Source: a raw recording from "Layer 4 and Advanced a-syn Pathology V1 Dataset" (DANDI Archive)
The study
Alpha-synuclein preformed fibrils, which seed Lewy-like aggregates, were injected into mouse primary visual cortex (V1), and neuronal calcium was imaged there in living mice: layer 4 at 3-6 months, and another mouse line at a later stage.

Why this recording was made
It is one of many runs, not chosen for its content. It is a spontaneous activity run from Scnn1a-Cre:GCaMP8s mouse 1151, 6 months after injection; the file does not say whether this mouse got fibrils or was a control. GCaMP8s, mainly in layer 4 excitatory neurons, brightens when they fire; it does not label aggregates. Left: two-photon fluorescence, fixed contrast. Right: same field, dF/F against each pixel's 30th percentile in this clip, black 0% to white +101%; fine speckle is noise and embossed edges are tissue motion. A cell active for most of the clip may look dim there. Raw frames 1529-2128 of 3000 (10 per s), four averaged per frame: 150 frames, 0.4 s apart, 0-59.6 s on the clip's clock. Averaging blurs fast events. Frames were rigidly aligned and smoothed; bleaching was not corrected. Scale not recorded; the view may be rotated or mirrored.

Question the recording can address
Without a stated stimulus, which cells change brightness, when, and are the changes isolated or shared?

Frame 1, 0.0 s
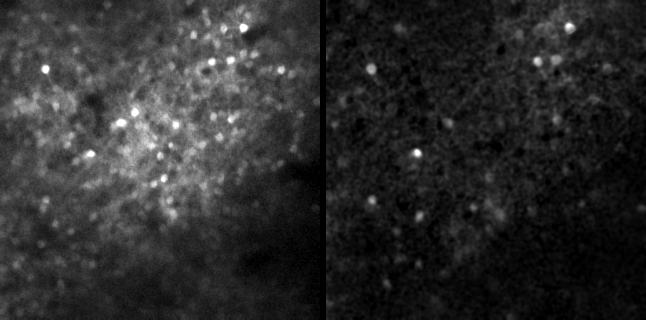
This is a patch of mouse primary visual cortex, where layer 4 excitatory neurons take in thalamic visual input and excite one another while local inhibitory cells, unlabelled here, restrain them. When a neuron spikes, voltage-gated channels admit calcium, which GCaMP8s binds and reports as a brightening that rises fast and fades over a few hundred milliseconds or more. The labelled cells appear as compact somata set in a diffuse glow of neuropil, their intermingled dendrites and axons; the dark gaps are probably blood vessels or their shadows, or weakly expressing tissue.

With no stated stimulus, the recording asks which cells fire by themselves and whether they do so together. Alpha-synuclein aggregates could disturb that balance, but this mouse's treatment is unknown and aggregates are unlabelled, so no pathology can be read from the activity.

At the start, activity is sparse. Ten scattered somata stand more than 40% above their own baseline, one in the close-up most strongly, while most neurons do not and the neuropil is only about a tenth above its own. Of a neighbouring pair near the centre of the labelled patch, both bright in raw fluorescence, the left member is moderately raised, whereas the other barely registers in dF/F. Bright cells like that one may hold a steady level, through high indicator content, persistently raised calcium or sustained firing, although the raw display saturates in the brightest somata. One frame cannot show whether the elevated cells fired together or are at different stages of decay.

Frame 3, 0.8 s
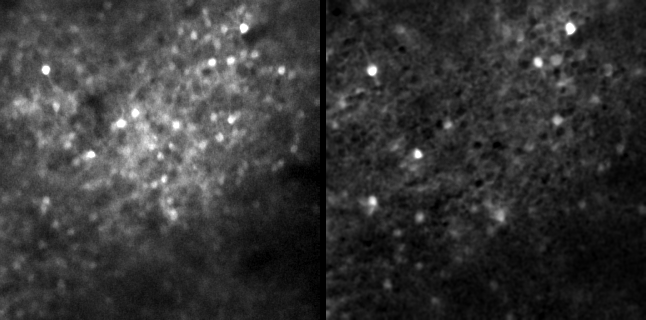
Several of the neurons that were already active gain calcium together, slightly ahead of a weak rise in the surrounding neuropil. Within the first 0.4 s the neuropil holds at about 11% above baseline, while the far-left soma, the topmost bright cell at upper right and one just below it gain 13 to 19 points of dF/F, and a soma below that upper-right group gains 23. By 0.8 s the far-left soma with a thin, dendrite-like process, the topmost cell and the lower-left cell have all brightened further, as has a patch at the lower edge of the densely labelled region, and the neuropil reaches 19%. Others hardly follow: a small soma low in the field barely changes, the left member of the bright central pair gains only modestly, and its neighbour stays near baseline.

Renewed spiking in a subset, with shared synaptic input raising calcium in the mesh of axons and dendrites, would fit. The tissue also shifts at 0.8 s, which gives embossed edges, but by well under a tenth of a soma's width, so movement alone does not readily explain the diffuse rise. A change in the animal's behaviour or arousal could drive both, but neither is recorded here.

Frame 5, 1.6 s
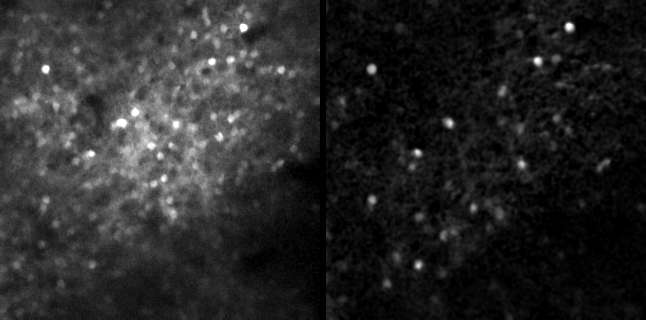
The shared rise gives way to staggered firing in individual neurons. The neuropil glow weakens through 1.2 s and returns close to baseline by 1.6 s, while the far-left, lower-left and topmost upper-right somata dim but stay elevated, as expected if their spiking slowed and calcium was being cleared.

Other cells join at different times. A soma above the centre, with a thin process, flares at 1.2 s and is already fading at 1.6 s. The left member of the bright central pair, one at the right of the close-up and a small cell low in the field instead are higher at 1.6 s than at any earlier time. The pair's other member stays at baseline, so neighbours need not fire together.

Common input probably reaches many cells, with each spiking according to its own threshold and inhibition. The tissue is displaced about as much at 1.2 s, when the glow is already falling, as at 0.8 s, so the glow does not simply follow movement and ebbing network input is the likelier reading.

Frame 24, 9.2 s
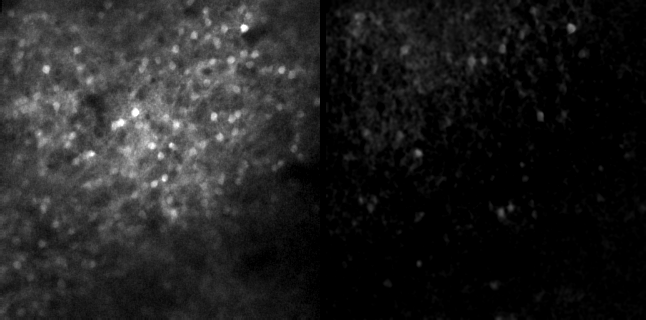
The individual bouts run their course over several seconds, and by 9.2 s few neurons remain well above baseline. The far-left soma falls first, by 2.8 s. The left member of the central pair and a small cell low in the field stay high through 4.0 s and have dropped by more than half at 5.6 s; the low one flares once more at 6.0 s. Beside the dark gap at the right edge, two neighbours are both active at 2.8 s, but one then declines while the other peaks at 4.0 s and falls by 4.8 s. GCaMP8s clears faster than this, so the sustained signals probably reflect repeated spiking, with the later falls marking its slowing.

A different, shared change follows: neuropil is low at 5.6 s, jumps by 6.0 s and stays raised at 6.8 s with a brighter patch at the labelled region's lower edge, is low again at 8.0 s, and is raised only toward the upper left at 9.2 s. Network input could wax and wane like this. At 5.6–6.4 s, however, the whole field softens in raw fluorescence and strong embossing darkens many somata at 6.0 s, so movement or a focal shift probably shapes that jump. The tissue's fine texture is restored by 9.2 s, which makes the late upper-left rise more likely to be neural.

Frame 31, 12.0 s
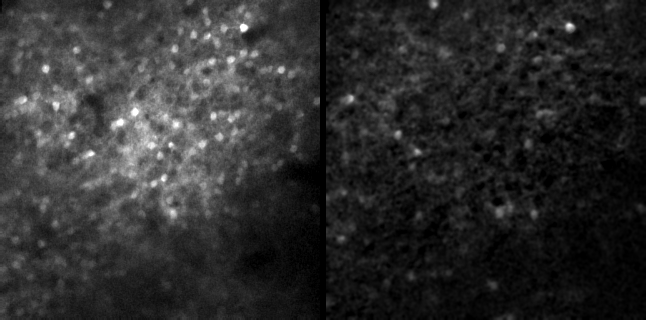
Layer 4 neurons keep firing on their own schedules, with bouts starting and ending in cells close to one another. A soma near the left edge is faintly raised from about 10.0 s, then climbs steeply from 11.2 to 12.0 s. Farther into the tissue, one of two neighbouring somata flickers around 40% dF/F through 11.2 s and is lower by 12.0 s, while the other builds to its highest level. A third, just beyond them, declines until about 11 s and rebrightens at 12.0 s. The topmost bright cell at upper right climbs to about 66% at 11.6 s and stays high, probably from repeated spiking.

The neuropil flickers, then spreads from its upper-left bias across most of the labelled region by 11.6–12.0 s. Shared synaptic input could do this. Embossing is present at 12.0 s, so the third cell's rebrightening may be partly movement, but the displacement is no larger than at 10 s, when the glow was weak, and the tissue's fine texture stays in focus. The left-edge cell's rise began earlier, which makes genuine firing more likely there.

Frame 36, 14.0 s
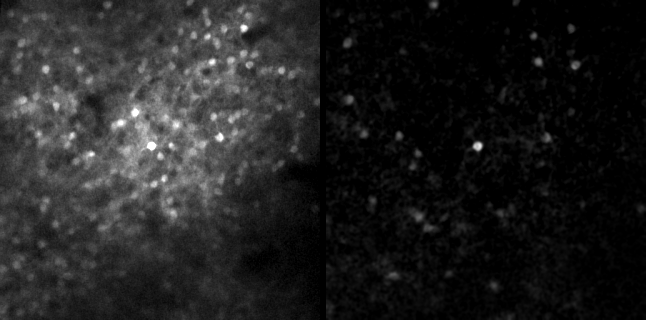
A cluster of neurons goes through a loosely shared bout, and then two separate cells start firing strongly as the surrounding activity subsides. The left-edge soma that was already climbing peaks at about 12.8–13.2 s. A cell just below it and two farther down rise over the same second, as do two neighbours at upper right, while the topmost cell there falls from its long plateau. Most of these then dim by 14.0 s, consistent with slower spiking and calcium clearance.

A central soma is near baseline until about 13.2 s, then rises steeply to about 80% at 14.0 s. A soma at upper right, silent until 13.2 s, also begins to climb and reaches about 40%. Both brighten while the neuropil falls, so bursts of spikes are more likely than diffuse contamination, and the shared timing of two distant cells could be common input or coincidence.

The neuropil stays raised through 13.2 s, then collapses, which ebbing network input could explain. A brief in-plane shift embosses the tissue at 13.6 s, but its fine texture is unchanged, so it gives little reason to doubt those onsets.

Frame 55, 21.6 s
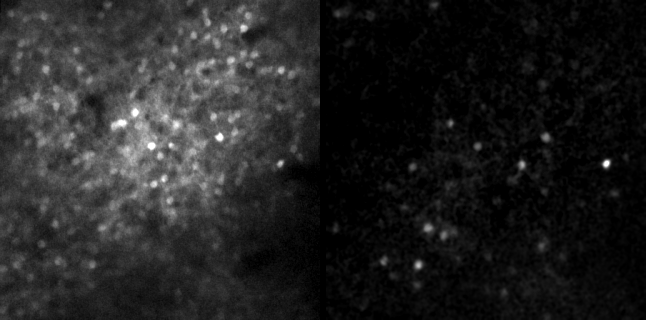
Activity passes to a different set of neurons, now mostly in the central, lower and right parts of the patch, while the left-edge cluster from the previous bout falls silent by 16.4 s. The central soma is not finished: after a dip at 15.2 s it climbs to a peak near 17.6 s, then fades over about 4 s, probably because its spiking slowed. Nearly every active soma dims at 15.2 s, but the neuropil is just as low when the central soma recovers at 15.6–16.0 s, so most of its dip probably reflects a pause in its own firing.

Beside the dark gap at the right edge, a soma that had been silent since about 7 s reappears at 17.2 s and reaches the top of the display range by 19.6 s as the central cell declines; it also brightens in raw fluorescence, supporting a real burst. A soma between them rises on a similar schedule, as do several lower-left cells, whereas one lower-left cell and one at upper right fade after 17.6 s.

Neuropil is raised slightly at 17.6 s and more at 20.4 s but not at 19.2 s, when embossing appears. These bursts outlast that flicker, suggesting overlapping individual firing rather than one synchronous event.

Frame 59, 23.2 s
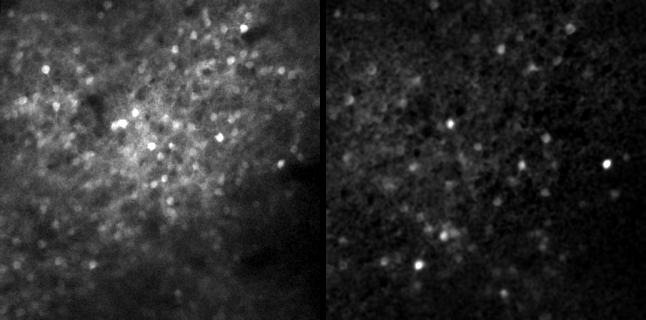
Several neurons deepen their bouts together, while cells touching or beside them do not follow. A bright neuron near the centre of the labelled patch climbs from about 36% to 80% between 21.6 and 22.4 s and keeps rising to 23.2 s, probably because repeated spiking keeps refilling its calcium. Over the same second a low cell in the left half of the field, already active, reaches the top of the display range, and one of two adjacent somata above it nearly doubles its signal. The other member of that pair fades, the soma touching the central cell gains only a faint signal, and the bright cell on its other side stays at baseline. An upper cell switches on by 22.4 s, and the cell beside the right-edge dark gap continues its long bout. Input shared by a scattered few could explain this, with inhibition or threshold excluding their neighbours.

The neuropil then rises, first in the lower centre and by 23.2 s across the left side. Shared synaptic input could do this. The tissue is displaced slightly around 22.4–22.8 s, and left-side somata appear as crescents or rings in dF/F, as small in-plane shifts would produce, so those cells' apparent return is not secure evidence of firing.

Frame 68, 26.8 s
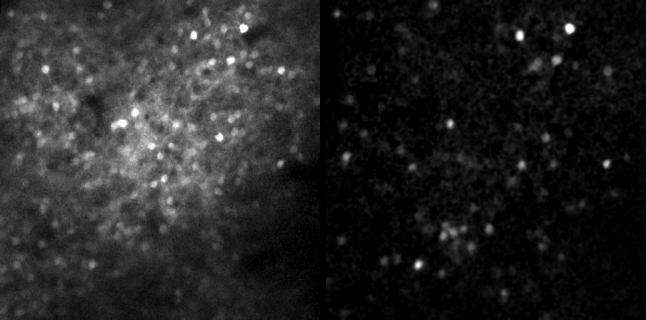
A pair of neurons at upper right starts a sustained bout almost together while several earlier cells are still firing. The topmost cell and a nearby soma climb from 23.2 s through 24.0 s and stay near the top of the range from about 24.4–24.8 s to 26.8 s. Both also brighten in raw fluorescence, so repeated spiking is likely. A third soma close by fades from 23.6 s and is nearly gone by 24.8 s, and two others just below reach clear signals only around 25.6–26.4 s. Shared input or mutual excitation could explain this loose grouping, but at this time resolution the two cannot be told apart.

A left-edge soma fires a shorter bout, rising from 24.0 s, peaking at 24.4 s and then decaying. The cell beside the right-edge gap declines slowly, as a tapering spike rate would produce, whereas the central cell holds near 90% until 26.4 s and a low cell in the left half of the field stays high.

Neuropil falls by 24.8 s, recovers fully by 25.2 s and is low again at 26.8 s. The upper-right pair holds through these swings, so diffuse contamination does not readily explain its signal.

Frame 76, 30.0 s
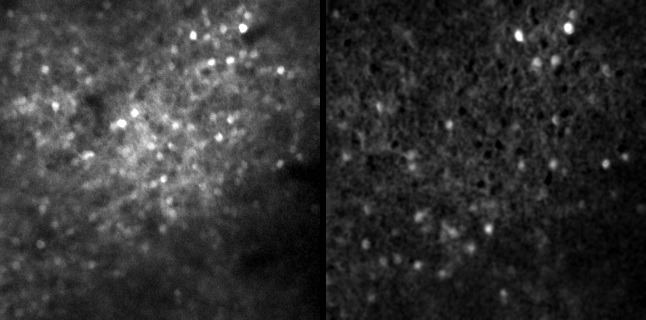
Activity at upper right now passes among neighbours instead of rising as one. The topmost cell stays high, but its partner from the earlier joint onset falls by 27.6 s and climbs again from 28.8 to 30.0 s. Just below them, one soma peaks at 28.0–28.4 s and then declines, while the cell beside it builds to about 29.6 s. If these cells share input, each still seems to follow its own spiking threshold and inhibition.

The long bouts of a low cell in the left half of the field and of the bright central neuron weaken sharply between 27.2 and 28.0 s, probably as spiking slows, although neither ends. A soma below the labelled region's lower edge instead builds steadily from 28.4 s to nearly 80% at 30.0 s, which suggests a bout of its own.

Neuropil flickers up at 27.2 s, then rises broadly at 30.0 s. Many somata look dark then, but they have not fallen: they hold the level of the preceding seconds while the glow around them rises, as quiet cells would inside active neuropil. Network input is therefore a reasonable cause. Slight displacement at 29.6–30.0 s still makes the newest faint cells uncertain.

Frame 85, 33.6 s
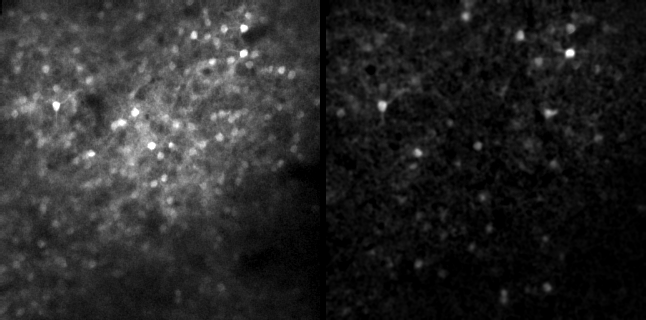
The same central neuron that burst at 14.0 s fires again, briefly and strongly, while the upper-right bouts weaken. Near baseline at 30.4 s, it is intensely bright by 31.2 s, falls to about 60% dF/F by 32.0 s and to under 30% by 32.8 s. That fast rise and decay over about 1.5 s, stronger than the neuropil change around it, suggests a short spike burst followed by calcium clearance, with perhaps a few later spikes.

The upper-right pair fades from about 31 s, and many lower-field somata fade too, although the low cell in the left half flares briefly at 32.8 s. A cell just below the pair switches on at 30.4 s, is strong by 31.6 s, weakens, then brightens fully by 33.6 s. A soma left of the left-hand dark gap declines until 33.2 s, then flares with a curved process, as calcium entering soma and dendrite during firing would do. The soma below that gap flares with it.

Neuropil peaks at 30.4 and 32.0 s and is weaker by 32.8 s. Tissue displacement continues through 33.2 s, so the thin process's visibility may be partly optical, but the somatic flares come as displacement and glow both decline.

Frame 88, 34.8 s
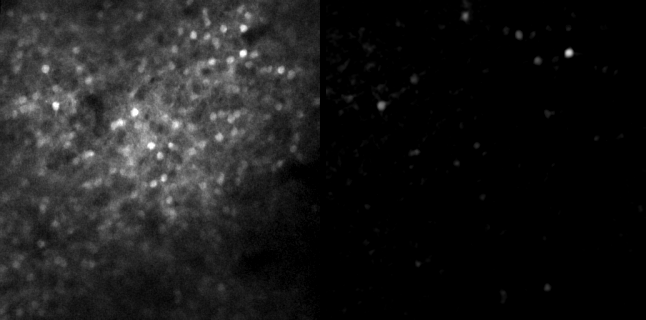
The population quiets sharply: neuropil calcium drops, and most active neurons fall toward baseline, leaving a few somata still elevated. The neuropil signal drops steeply by 34.0 s and is below baseline by 34.4 s, probably as shared synaptic input ebbs. The soma below the left-hand dark gap that was bright at 33.6 s fades stepwise, and the topmost upper-right cell is lost by 34.8 s. The bright soma just below it dips at 34.4 s but stays high, so repeated spiking probably keeps its calcium raised independently of its surroundings.

The soma left of the dark gap declines more slowly, consistent with clearance after its flare. Its curved process disappears with the neuropil by 34.0 s, while the short one beneath it persists then, so the longer process's earlier visibility probably depended partly on diffuse signal.

The fall starts before embossing peaks at 34.4 s, so movement does not readily explain it. Against the trend, the far-left soma brightens in raw fluorescence from about 17% below its baseline to about 13% above it. It was active for much of the clip, so its raised baseline hides this in dF/F; firing that resumes is a likely explanation.

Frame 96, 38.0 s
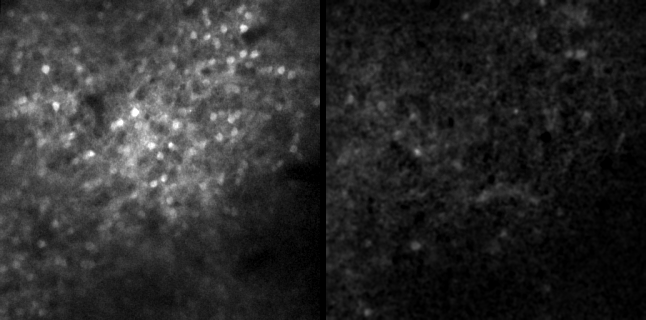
Firing shifts from the upper-right cell to a small group on the left, and then the neuropil rises broadly. The soma that had outlasted the quieting at upper right declines steadily, from about 77% at 34.8 s to 26% by 36.8 s, slowly enough that its spiking probably tapers off. The soma below the left-hand dark gap, which had just faded, fires again: it is faint at 35.2 s, peaks near 57% at 36.0 s and decays to under 30% by 37.6 s. It is still clear when the neuropil vanishes at 36.8 s, so a real spike burst is likely. The soma left of the gap briefly regains signal at 35.6 s and then declines, while its neighbour toward the left edge climbs to about 36.4 s and then fades, so these nearby cells are at different phases.

Neuropil rises around 36.0 s, mainly on the left, collapses by 36.8 s and spreads across the patch at 38.0 s, with a stronger band along the labelled region's lower edge. Shared synaptic input could do this. The soma-sized spots that look dark at 38.0 s were already at or below their own baseline for seconds, so they are quiet cells set off by the glow and do not indicate a focal shift.

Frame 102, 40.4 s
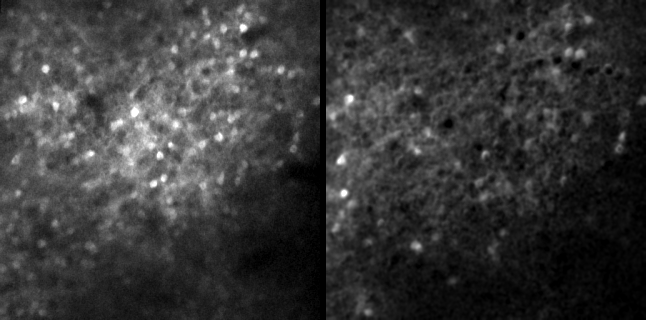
Three neurons along the left edge begin firing in close succession, inside a wider rise in neuropil calcium. The lowest, faint since 38.4 s, jumps by 39.6 s. The one above it is no brighter than the surrounding glow at 39.2 s, appears by 39.6 s and is strong by 40.0 s, while the uppermost builds more gradually to 40.4 s. All three also brighten in raw fluorescence and far exceed the surrounding glow, so spiking recruited by shared input or mutual excitation is plausible. Onsets across the whole patch also cluster around 39.2–40.0 s, more than independent cells would be expected to produce.

Before this, the neuropil sinks to baseline by 39.2 s, yet the soma below the left-hand dark gap flares again at 38.4 s and stays bright through that low point. It fades to 40.0 s as the glow returns, suggesting a separate burst in a cell not tied to the population swing.

The late rises in the upper-right pair and beside the right-edge gap are less secure, because the tissue is displaced at 39.6–40.4 s. The row of dark spots there is not evidence of lost focus: those somata stay at their own baseline while the neuropil around them brightens.

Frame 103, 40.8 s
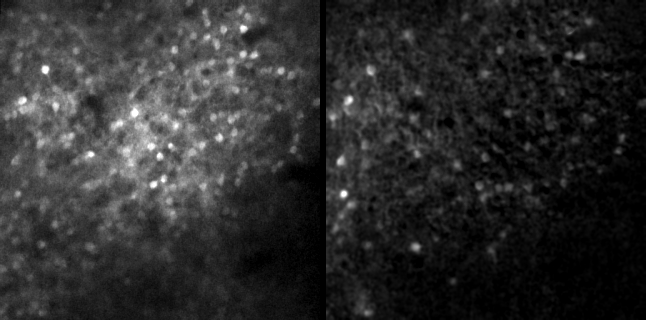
The shared neuropil rise halves within 0.4 s, while the left-edge neurons stay active. Neuropil calcium drops most across the centre and right of the patch and less on the left. The three left-edge somata dim modestly, the lowest least, and a lower-left soma holds, so continued spiking or incomplete calcium clearance probably sustains them without the surrounding glow.

One soma moves against the trend: the far-left cell at upper left brightens in both dF/F and raw fluorescence as the glow around it falls, which makes a new bout of firing plausible, although displacement at this moment leaves some doubt.

The upper-right pair fades with the neuropil, which strengthens the doubt about its earlier rise. A row of faint somata near the labelled region's lower edge stands out, but most are no brighter than at 40.4 s. They become visible mainly because the glow recedes, and one flickers on and off as the tissue shifts from frame to frame. That row is therefore weak evidence for shared firing, and the small in-plane shift is explanation enough without a change of focus.

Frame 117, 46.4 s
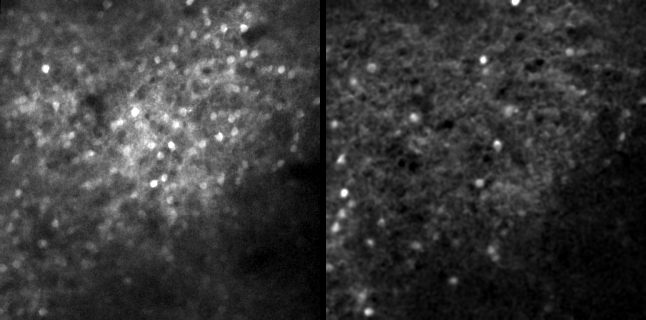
Neurons now start long bouts at staggered times, some singly and some together. A soma right of the patch's centre and one just below the left-hand dark gap climb almost together from 41.6 s. The first is at the top of the display range from 42.0 to 43.2 s, halves by 44.8 s, partly recovers by 46.0 s and is still raised at 46.4 s; the second stays high throughout. A quiet cell above the first switches on abruptly at 43.6 s, peaks near 44.0 s and stays bright. All three brighten in raw fluorescence and far exceed the glow, so repeated spiking is likely. A soma at the field's upper edge is strongly active from 43.6 s, although tissue shift can affect a cell cut by the border.

Along the left edge, the uppermost cell fades to about half by 42.8 s and further by 44.0 s, while the other two stay high, so their shared onset did not produce a shared ending. The faint row near the labelled region's lower edge persists, and two of its members brighten to about 60% at 44.0 s, so some of that row is firing.

At 46.4 s a small central neuron flares as neuropil rises broadly. Its rise exceeds the glow, which favours spiking; the dark somata around it are quiet cells holding their level.

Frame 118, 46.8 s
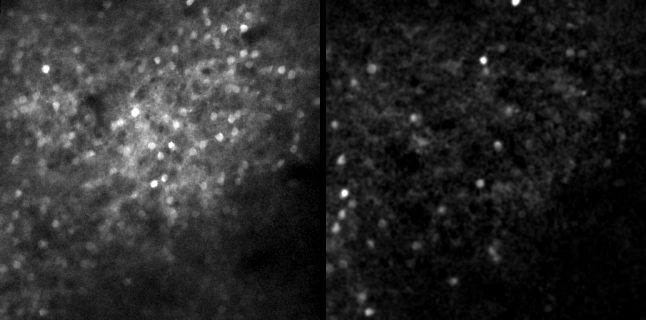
The shared neuropil rise falls by about half within 0.4 s, but the most active neurons keep their calcium. The diffuse signal falls across almost the whole labelled patch, while the upper cell in its long bout and the lowest of the left-edge trio do not change, and the middle one of the trio and the somata below it dim but stay bright. The strongest signals therefore do not depend on the surrounding glow, and continued spiking or incomplete calcium clearance probably sustains them.

The small central neuron that flared at 46.4 s loses about 20 points of dF/F, roughly twice the loss in the neuropil around it. Part of that dimming is lost background, and part is probably its own calcium starting to clear. The soma beneath it, near the patch's lower edge, barely changes.

Ebbing synaptic input could lower the neuropil this fast, since GCaMP8s clears quickly. The faint somata that stand out at upper right as the glow falls have themselves dimmed or held steady, so they are unmasked by the darker background and are not new onsets.

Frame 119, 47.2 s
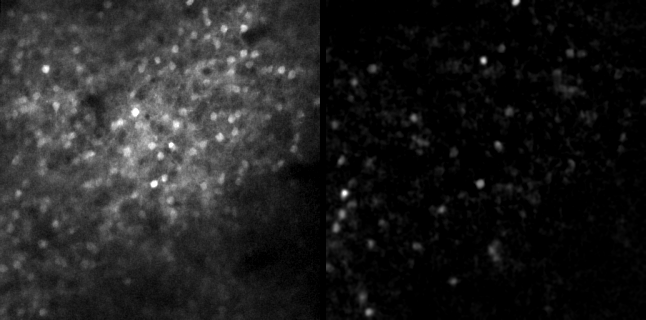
The shared neuropil calcium keeps falling and is now near baseline across most of the patch, leaving scattered active neurons against a quiet background. The drop is greatest through the centre and left, while a faint patch persists at upper right. The lowest left-edge soma stays intensely bright and the soma near the labelled region's lower edge barely dims, so repeated spiking probably continues to refill their calcium. The middle left-edge soma instead loses nearly half its signal, so the trio's bouts are now ending separately.

The upper cell in its long bout and the small central neuron lose about a third of their signal, and a faint soma just beneath the upper cell almost disappears. Slower spiking and calcium clearance fit, although the lost background accounts for part of each fall.

A faint soma left of the small central neuron and others at upper right become easier to see, but they hold steady or dim. They emerge because the glow around them recedes, so none is a secure onset of firing.

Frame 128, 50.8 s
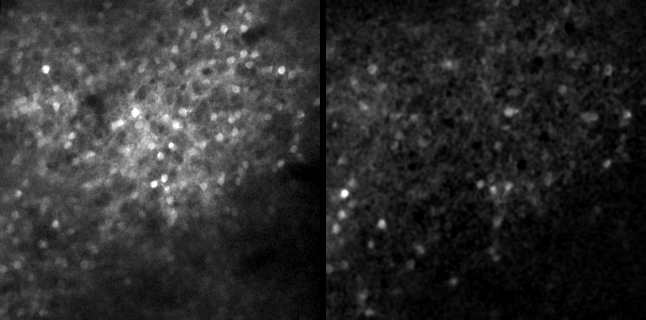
The long bout of the upper neuron ends as a short one comes and goes on the left edge, and a broad neuropil rise then returns. The upper cell fades stepwise, from strong at 47.2 s to about a fifth of its earlier signal by 49.2–50.4 s. This is slower than GCaMP8s clearance alone would predict, so its spiking probably tapers off. The second soma below the brightest left-edge cell flares by 48.0 s, holds through 48.8 s and is fading by 49.6 s, while that brightest cell stays high throughout, again showing neighbours with independent bout lengths.

Neuropil calcium rises slightly at 48.4 s, mainly on the left, nearly vanishes by 49.6 s and spreads across the patch by 50.8 s. Shared input could drive this last rise. Somata that look dark within it have not dropped, and the tissue is nearly still, so neither movement nor lost focus readily explains it. A pair at the labelled region's lower edge climbs from about 10% to above 50% between 50.0 and 50.8 s, as does a lower-left soma. All three also brighten in raw fluorescence by far more than the glow, so recruitment by the same input is plausible.

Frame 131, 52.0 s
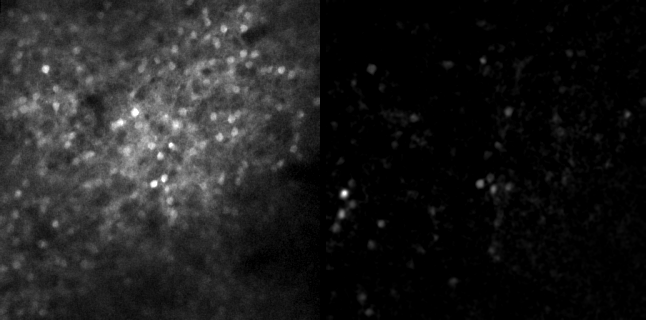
The shared neuropil signal peaks and then collapses, while a few neurons keep their own calcium raised. The diffuse glow strengthens at 51.2 s, mostly on the left, fades by 51.6 s and is at or below baseline almost everywhere by 52.0 s. The brightest left-edge soma barely changes and the one below it persists, probably through continued spiking.

The lower-left soma that looked like a firing candidate falls stepwise from 50.8 s, as slowing spikes and calcium clearance would produce. The upper neuron whose long bout had ended flares again at 51.2–51.6 s, holding its level as the glow weakens, then dims, so a brief second burst is plausible. At the labelled region's lower edge, the pair peaks at 51.2 s and outlasts the glow, though weakened, and a soma beside it stays clearer. That group's signal is therefore probably real.

Ebbing synaptic input could lower the neuropil, and the larger swing on the left suggests a regional source. The drop also reaches weakly labelled tissue, to a smaller degree, so scattered light from the labelled patch or an overall brightness change may contribute.

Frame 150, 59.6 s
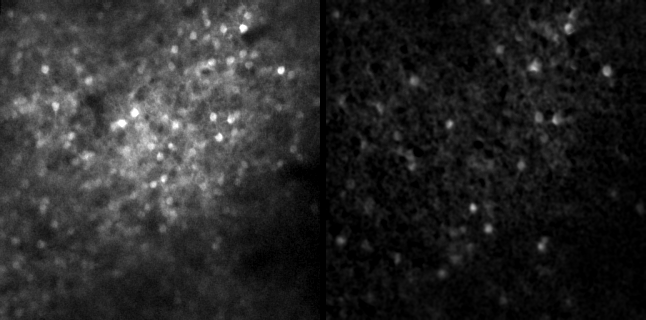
The patch first sinks into one of its quietest states of the clip, and then a different set of neurons rises with a broad neuropil signal. The brightest left-edge soma drops from about 87% at 52.0 s to 59% by 53.2 s and keeps fading to 56.0 s, ending its long bout. At the labelled region's lower edge, one soma declines at a similar pace and the pair beside it is lost sooner. One soma right of centre peaks near 54.4 s and then fades, so isolated firing continues briefly during the lull.

By 56.8–57.2 s the left member of the bright central pair reappears, and it is strongest at 59.6 s. From 57.6 s several somata in the lower and right parts of the patch build to 40–60%. The topmost upper-right cell, one farther right and two neighbours below them then brighten strongly between 58.4 and 59.6 s, the first two clearly in raw fluorescence too. Shared input recruiting these cells is plausible. Slight displacement from 56.8 s could exaggerate individual signals, but the two central somata that look dark were already below baseline, so a focal shift is not needed.

